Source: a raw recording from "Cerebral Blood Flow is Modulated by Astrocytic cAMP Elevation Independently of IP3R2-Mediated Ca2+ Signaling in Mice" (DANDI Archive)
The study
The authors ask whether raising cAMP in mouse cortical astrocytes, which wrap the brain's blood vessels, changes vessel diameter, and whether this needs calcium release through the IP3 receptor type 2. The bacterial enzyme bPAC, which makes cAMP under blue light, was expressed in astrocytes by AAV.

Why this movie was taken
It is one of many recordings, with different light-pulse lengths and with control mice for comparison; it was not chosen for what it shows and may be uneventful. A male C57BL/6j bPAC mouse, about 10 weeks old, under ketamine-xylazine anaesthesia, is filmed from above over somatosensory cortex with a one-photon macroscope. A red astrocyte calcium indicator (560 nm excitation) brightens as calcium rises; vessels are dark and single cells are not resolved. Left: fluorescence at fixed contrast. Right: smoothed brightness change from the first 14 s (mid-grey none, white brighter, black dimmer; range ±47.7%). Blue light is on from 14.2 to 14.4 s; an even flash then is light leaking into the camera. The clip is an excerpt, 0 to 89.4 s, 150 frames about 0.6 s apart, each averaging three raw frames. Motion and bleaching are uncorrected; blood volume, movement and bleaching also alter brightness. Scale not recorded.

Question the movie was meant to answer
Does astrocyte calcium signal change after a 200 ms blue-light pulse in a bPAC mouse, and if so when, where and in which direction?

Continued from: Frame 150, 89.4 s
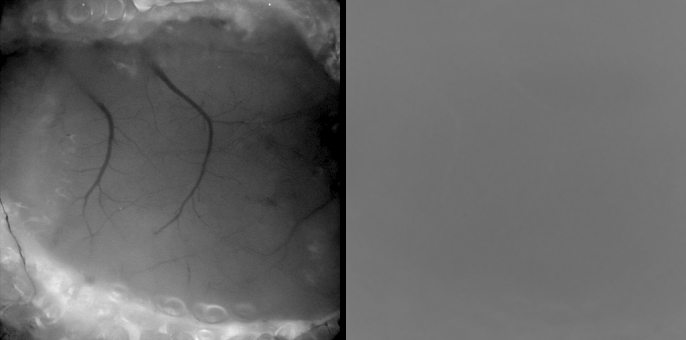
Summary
Astrocytes link synapses to blood vessels, and release from internal stores is a major source of their calcium signals. Here bPAC should make cAMP inside them when blue light arrives, bypassing their usual receptors. The pooled astrocyte signal stayed flat until 14.2 s, apart from under 1% of slow dimming. An even step at 14.4 s, including non-tissue areas, was light leak. By 15.0 s it had gone, leaving about 2 points in the central cortex only. Calcium then rose across much of the cortex: about 12% between the trunks at 15.6 s, 26% at 16.2 s and 46-50% around 18.0-18.6 s. No front crossed the tissue, so many astrocytes probably responded in parallel. The signal fell more slowly than it rose, as expected when pumps only gradually outpace release, reaching 21% between the trunks at 23.4 s and baseline by 42-45 s. By 58.8 s it had sunk 6-7% below baseline and stayed low to 89.4 s, partly through slow dimming that controls share. The main pial trunks kept their calibre within about 2%.

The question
Yes: the astrocyte calcium signal rises after the pulse, then falls back and ends slightly low. A small rise is probably present at 15.0 s, about 0.6 s after light off; it is unmistakable at 15.6 s, and the peak comes about 4 s after the light. The rise covers most of the cortex. It is strongest and earliest between and around the trunks, and it peaks and recovers up to a second or so later toward the edge, including the outer side of the first trunk. Two control mice given a 3 s pulse show the light leak and about 1 point for a fraction of a second, but no rise. Three other bPAC recordings, one from this mouse, rise with a similar time course. Light alone or coincidence is therefore unlikely, and bPAC-made cAMP is the probable trigger. The late dip cannot be assigned to calcium.

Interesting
The late dip (58.8-89.4 s) outlasts the transient. Controls dim by 2-3% by 59 s and 4-5% by 89 s, so the excess here is about 3-4 points at first and 1-2.5 at the end. Astrocytes may hold calcium low while stores refill, or added blood may absorb light. I am confident of the dimming and fairly confident of the excess, though control mice may bleach differently, and unsure of its cause; a calcium-independent reference and blood-volume imaging would help.

The centre rises, peaks and recovers before the edge, and the other bPAC recordings share this order. A graded dose of blue light or bPAC could explain it, or a slow outward spread. I am sure of the pattern; expression maps, varied illumination and two-photon imaging would test the cause.

The rise outlasts the light by seconds, yet calcium falls from 4 s although bPAC activity takes about 10 s to fade in other cells (PMC8522238), so the brake is probably downstream of cAMP production. One possible route is known: protein kinase A strengthens release through IP3 receptor types 1 and 2 (PMC5471599). Neuronal or noradrenergic feedback is also possible. The same mouse rose only about half as far after a 1 s pulse, so calcium does not simply scale with light; earlier stimulation might matter, but the order of the recordings is unknown. A cAMP sensor, protein kinase A inhibition, receptor blockers and IP3 receptor type 2 knockouts could separate these.

